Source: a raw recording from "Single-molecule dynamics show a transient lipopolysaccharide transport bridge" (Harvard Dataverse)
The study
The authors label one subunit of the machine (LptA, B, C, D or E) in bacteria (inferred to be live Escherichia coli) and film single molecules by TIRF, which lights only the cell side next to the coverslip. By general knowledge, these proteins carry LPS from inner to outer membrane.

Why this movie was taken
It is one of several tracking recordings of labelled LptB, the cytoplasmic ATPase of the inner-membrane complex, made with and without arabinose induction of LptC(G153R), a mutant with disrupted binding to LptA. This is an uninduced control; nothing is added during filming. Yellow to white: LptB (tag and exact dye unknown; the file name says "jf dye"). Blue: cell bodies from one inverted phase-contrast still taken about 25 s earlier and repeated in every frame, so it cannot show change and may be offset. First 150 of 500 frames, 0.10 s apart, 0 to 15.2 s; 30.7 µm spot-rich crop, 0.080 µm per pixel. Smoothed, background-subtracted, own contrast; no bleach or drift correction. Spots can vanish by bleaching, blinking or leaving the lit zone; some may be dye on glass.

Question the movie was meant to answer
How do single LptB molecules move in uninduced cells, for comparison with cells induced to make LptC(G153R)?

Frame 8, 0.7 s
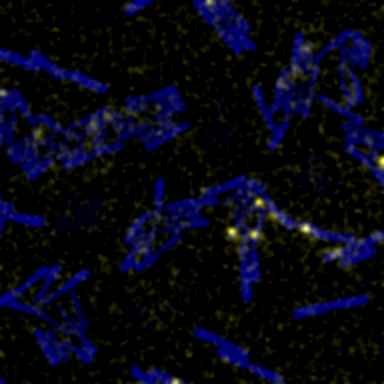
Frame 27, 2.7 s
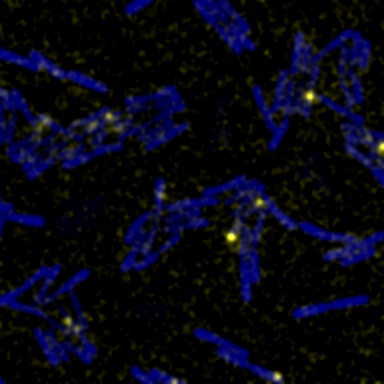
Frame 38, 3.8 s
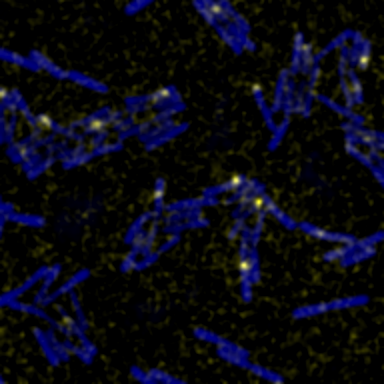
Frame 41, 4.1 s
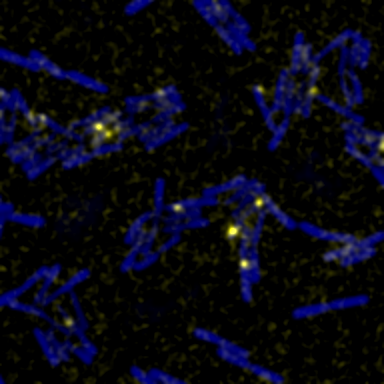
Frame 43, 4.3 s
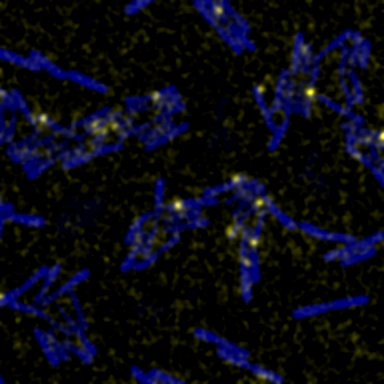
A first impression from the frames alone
A travelling LptB pauses at a place where LptB is also seen early and late in the movie. Seen: LptB at this place at 0.7 to 0.8 s is lost by 1.2 s. Another molecule runs about 0.7 µm from 5.2 to 5.4 s and then lingers here (5.6, 6.0, 6.4 s). LptB is again within a few tenths of a micrometre, by eye, at 12.1 to 13.9 s. The notes treat these visits separately. Inference: a chance pause in diffusion need not coincide with earlier and later stops, so a lasting capture site is possible, such as an outer-membrane island holding LptD/LptE or a local wall or pole feature. A cell end or overlap within the lit zone would also concentrate visits without any binding.

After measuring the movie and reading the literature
Repeat LptB visits do not need a trap
In one bacterium, three of four tracked LptB molecules passed the same place near a cell end, but they kept moving there and plain random diffusion gives such a coincidence about one time in three, so the movie does not show a capture site.

First, what is missing or adverse. The source paper could not be opened. No LptD or LptA label exists, so any binding partner is untested. Recurrence itself turns out to be a weak test: it separates free diffusion from a trap poorly. My earlier figure of 95% for chance recurrence was a misreading of a check and is withdrawn.

LptB powers LPS export from the inner membrane. A place where molecule after molecule stops could mark a fixed export port. What is seen is narrower: in one cell body, three of four tracked molecules shared a 0.5 µm stretch near one cell end, at frames 7-12, 49-66 and 115-138. The run of about 0.71 µm before the second visit is real in the fits, though a swap between molecules is possible. The site is the lower end of a thinner upper cell, judging by a dip in the phase image.

The molecules did not stop. During the lingering phase the spot wandered with SD 1.4-1.7 px, against 0.4-0.5 px for a stationary spot nearby. The tightest eight-frame spread was 0.066 µm, within the range of free diffusion (medians 0.048-0.063); a simulated trap holding molecules for 1 s gives a value this loose in 5% of runs, but a 0.3 s trap does so in 12%. A long hold is therefore unlikely; a brief one remains open.

Coincidence is adequate without being overwhelming. Free diffusion with these track lengths gives at least three of four shared visits in 31-39% of runs for a 3.4 µm body, 47-50% for a shorter body and 16-24% for a narrower stretch. A pause as tight as the one seen occurs in 23-55%. The site was also picked by eye, and eight places in the movie have three or more tracks.

Evidence against plain chance: mobile tracks revisit places more than local shuffles predict in five of five other movies, roughly twofold, though only at the edge of the null here (10; 1-10). Both induced movies opened show it too. Uneven lighting and unequal labelling of cells were not separated. Dimming away from the site is general to tracks, so it does not prove a lit-zone effect, and the haze is flat along the body.

Inner-membrane proteins are already described as generally free to diffuse, with island capture shown only under a colicin bridge (PMC5852019); TonB tracking used the same kind of simulation (PMC5147803). I find nothing new: three visits seen, capture not supported, cause untested.

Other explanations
(1) TIRF lit-zone or pole geometry: possible contributor, about 15% as main cause, not shown. Spots dim away from the site (rho -0.51 and -0.57), but with time-shift testing p=0.11 and 0.045, and dimming away from a track's own centre is general (13 of 18 tracks in this movie; median rho -0.11 to -0.31 in six movies), so it is not site-specific. Spot-free haze is flat along the body (17.2 to 14.0), which speaks against a sharp bright patch. (2) Lasting capture site, about 8%: fits the return visits and a roughly twofold general revisit excess; against it, no stationary dwell. No LptD or LptA label, so mechanism is wholly untested. (3) The same molecule going dark and returning: overlaps with (1) and the best explanation; gaps here are about 3.7 and 4.9 s; revisit rate in this movie falls from 0.118 at 0.4-1.5 s to 0.026 at 4-8 s but is 0.055 beyond 8 s. Identity cannot be told. (4) Dye on glass: against, spots move several pixels. (5) Molecules in two abutting cells: not resolvable in the phase still. (6) Stage drift: excluded for frames 1-49 only, by the stationary spot; later frames unchecked.

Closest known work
Nearest opened: PMC5147803 (passages), single-molecule tracking of TonB and FepA in E. coli membranes with simulations of cell curvature and exposure blur; TonB confined to 0.266 µm radius. Same: tracked inner-membrane protein, geometry-aware simulation. Differs: not Lpt, many tracks, real confinement fitted. PMC5852019 (passages): inner-membrane proteins generally diffuse freely; colicin-bridged TolA is restricted by outer-membrane islands. Same: proposed capture mechanism; differs: needs colicin, not Lpt. PMC11912417 (passages): LptD in randomly distributed islands; no LptB tracking. PMC13590524 (passages): LptD and new LPS at discrete stochastic sites, no polar enrichment; no LptB revisits. PMC10842706: not openable. PMC12594526: search result only. Nothing is left as new.

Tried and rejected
Earlier reading that simulations give ≥3 visits in about 95%: wrong, a misread of; replaced by checks. First trap simulation started walkers uniformly and showed no effect of the trap, so it had no power; rerun from equilibrium. Earlier claim that dimming shows membrane leaving the lit layer: dropped, as dimming is general and weakly significant. Whole-component shuffle (26 vs 6) rejected because it merges cells and counts track fragments; redone with local shuffles, mobile tracks and long gaps. Drift and stuck dye: see a check. Not possible here: frames 151-500, two-colour LptD, resolving the cell junction. The processing could affect details: smoothing and 2x enlargement broaden spots (fitted sigma about 3 px), the spot-rich crop favours busy places, and the TIRF projection hides height; none creates three visits, but the choice of crop and site inflates coincidence.

